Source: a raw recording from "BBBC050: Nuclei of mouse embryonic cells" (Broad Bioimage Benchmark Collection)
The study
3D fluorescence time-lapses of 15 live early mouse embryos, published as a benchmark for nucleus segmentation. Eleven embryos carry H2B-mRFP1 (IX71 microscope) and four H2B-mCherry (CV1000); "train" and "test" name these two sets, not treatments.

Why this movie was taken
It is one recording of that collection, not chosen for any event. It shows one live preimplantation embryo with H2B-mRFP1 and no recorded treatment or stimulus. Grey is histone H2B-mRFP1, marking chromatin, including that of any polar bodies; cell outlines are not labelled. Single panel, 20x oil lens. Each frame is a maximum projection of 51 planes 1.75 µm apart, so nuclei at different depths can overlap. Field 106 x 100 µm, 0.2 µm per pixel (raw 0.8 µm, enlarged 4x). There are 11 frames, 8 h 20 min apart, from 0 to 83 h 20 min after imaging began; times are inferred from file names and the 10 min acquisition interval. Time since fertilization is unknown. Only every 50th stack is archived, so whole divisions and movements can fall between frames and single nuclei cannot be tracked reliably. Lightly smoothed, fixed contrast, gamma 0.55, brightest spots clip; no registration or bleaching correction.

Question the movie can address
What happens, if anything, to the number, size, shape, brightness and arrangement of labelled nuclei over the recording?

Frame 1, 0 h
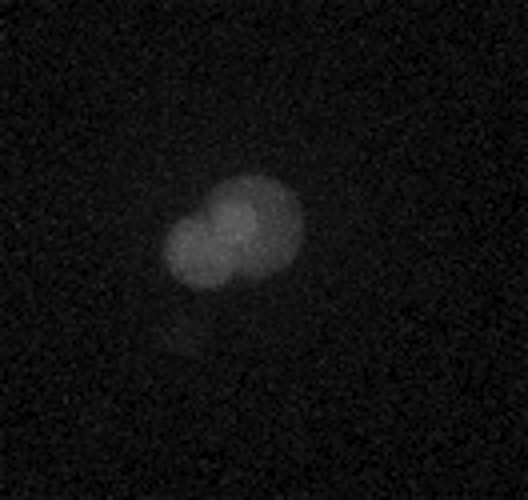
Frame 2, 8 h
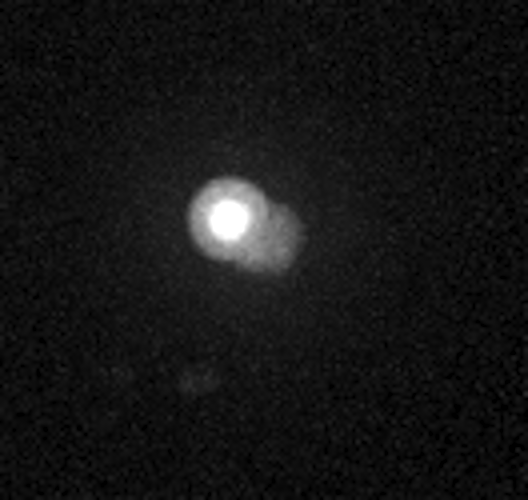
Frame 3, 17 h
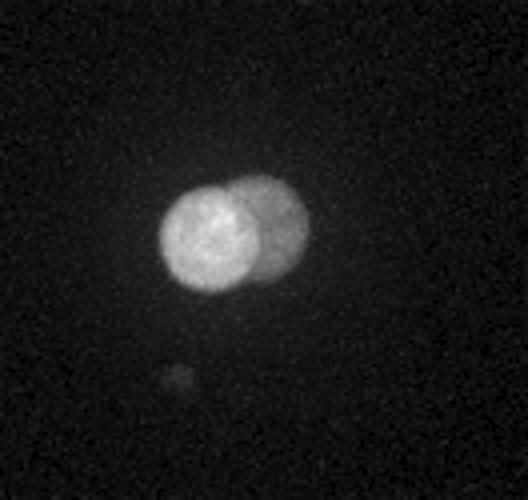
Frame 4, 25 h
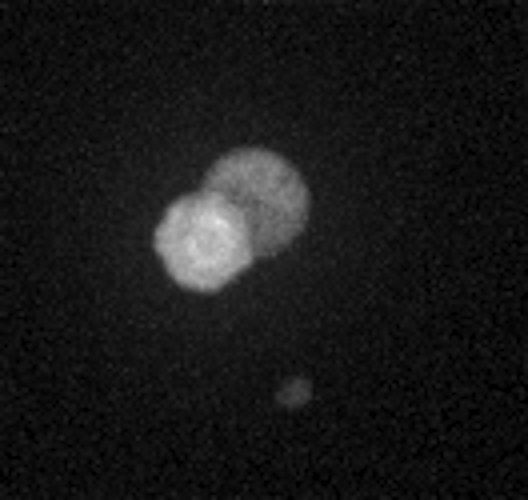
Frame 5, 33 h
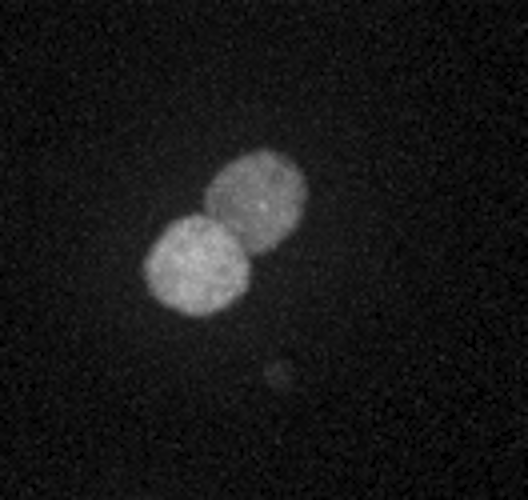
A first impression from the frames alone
A very bright compact H2B body sits in only one of two nuclei and is lost within about 8 h. At 8 h a saturated round body about 8-9 µm across is centred in one roughly 15 µm nucleus, and the other nucleus has none. By 17 h it is gone, no comparably bright body appears elsewhere, and both nuclei are larger and still bright. This fits a temporary store of excess histone in a nucleolus-like body, or compact chromatin, that is released as the nucleus expands. The asymmetry is unexplained: sister nuclei share cytoplasm and reporter supply, so they should store alike. Possible causes are unequal inheritance, a slight difference in cell-cycle phase, or an overlying polar body that was later hidden or degraded.

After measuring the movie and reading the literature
Tagged histone fills a nucleolus-like body early on
Eight hours into this mouse embryo movie one of two nuclei shows a single round, overexposed ball of tagged histone; a fainter ball sits in the larger starting nucleus of all four embryos checked, so it is probably injected reporter gathering in the egg's unusual nucleolus, although no marker tested this.

What cannot be tested comes first. No z planes, nucleolar marker or 10 min frames are available, so the position, identity and exact stage of the body remain inferences. A maximum projection can place an object above or below a nucleus inside its outline, and 8 h sampling hides any division between frames.

What is seen is one event in one embryo. At 8 h one nucleus holds a round clipped body, 6.9 um in its core and about 9 um overall, at least 2.3 times its nucleoplasm and within 0.3 um of the nuclear centre. At 17 h nothing clips and both nuclei are about 20 um.

Is the neighbour really empty? It is mostly covered and about 2.2 times dimmer. I first thought depth might hide a matching body, but a simulation went against this: at that dimming an 8.5 um body would be found at 96% of positions, and none is. Weaker clumps, like those of Emb11, would escape entirely.

The best clue is at 0 h. In 4 of 4 embryos the larger pronucleus contains one round body, roughly 7-10 um wide. In Emb09 it is not an effect of overlapping pronuclei. The smaller pronucleus of the other three embryos also has a weaker concentration, so exclusivity is not the rule. The pattern fits the nucleolus precursor body of mouse pronuclei, and overexpressed tagged H2B is known to enter nucleoli in cultured cells. I infer that injected reporter gathers there, at about 70%. 'Excess histone' and 'release on expansion' are untested, because new synthesis dominates the signal.

The asymmetry depends on stage. Nuclear size, and the fact that the body now sits in the smaller nucleus, suggest early two-cell sisters. Developmental order suggests pronuclei: Emb07 and Emb08 are in first mitosis at 8 h, and Emb09 later lags all three. I cannot decide. In the only other embryo in interphase at 8 h, Emb11, the two nuclei hold several clumps in similar amounts, so the one-sided pattern repeats in 0 of 1.

An overlying polar body would have to be a second one, at least 29 times brighter than the one visible. A mitotic plate of similar clipped area exists in Emb08, but Emb09 lacks the cytoplasmic plateau seen there.

The source passages read do not mention such bodies. The nearest opened paper is PMC6165600, on H2B-ECFP in nucleoli of cultured cells. What is left is a probable embryo example of a known reporter behaviour, with an unexplained but single asymmetric case.

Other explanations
1. Polar body projected onto the nucleus, about 8%. For: a maximum projection can produce exactly this picture, and there are no z planes. Against: a polar body is visible elsewhere in the same frame, peak 0.034, at least 29x dimmer; body concentric to 0.26 um. The paper says polar bodies do express the mRNA, so a bright one is not impossible.

2. Condensed chromatin or a mitotic plate end-on, about 9%. For: Emb08's mitotic mass has nearly the same clipped area (918 vs 929 px). Against: the sharp 15.5 um disc around it; background falls smoothly (21.7 to 8.9 x10^-3 from 14 to 30 um) without the cytoplasmic plateau of mitotic Emb07 and Emb08.

3. Unequal histone storage between true sister nuclei, about 10%. For: a matching large body in the other nucleus is excluded at 96% of simulated positions. Against: sisterhood not established; weaker or split bodies untested; 1 of 1 comparable embryo has similar sisters. A difference in NPB fusion (one large vs several small) would be an ordinary form of this.

4. Heterochromatin gathered at or around the NPB, about 3% alone.

5. Display artefact: clipping and gamma hide the true peak and inflate flatness, but do not create the body.

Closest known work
Nearest: PMC6165600 (opened, passages): overexpressed H2B-ECFP is sequestered in nucleoli, cell to cell variable and declining over days. Same: tagged H2B in a nucleolus, transient. Different: somatic cell lines; nucleolar marker used.

PMC6101414 (opened, passages): single NPB in mouse pronuclei, imaged live with EGFP-NPM2 and H2B-mCherry. Same: size, number, stage. Different: passages read do not say that H2B fills the NPB.

PMC12091869, PMC11065130 (opened, passages): reviews; NPB persistence to 2-cell. No H2B-reporter store in passages read.

PMC5440048 (opened, passages): eGFP-H2B in zygotes, nucleoli marked in a figure not viewed; brightness not stated.

PMC8321678 (opened, passages): maternal/paternal difference of H3.1/3.2 at the perinucleolar region. Same: parental asymmetry near the NPB. Different: H3, perinucleolar region.

PMC7348780 (opened, passages): rings of heterochromatin around NPBs; no H2B store.

Left as new: at most a live-embryo example of the nucleolar H2B effect, at 0 h in 4 of 4 embryos, with identity unproven.

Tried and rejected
Overlap brightening as cause of the 0 h body in Emb09: rejected, though the overlap lens away from the body is mildly brighter (0.110 vs 0.077 and 0.091), so some light adds. 'Depth hides a matching body in the other nucleus', which I first favoured: came out against me. Polar body as main cause: disfavoured. Mitosis: disfavoured; the plateau test does detect Emb07 and Emb08. Histone budget: body at least 172-322 units, nucleoplasm 697-761, 17 h nucleus about 2508; new synthesis dominates, so release cannot be tested, and peak-projection values are not true integrals. The automatic list merged overlapping nuclei in Emb09 frames 1 and 3-6; those values were not used. The frame 5 polar-body search hit a nucleus and was discarded. Opening Emb10 failed.

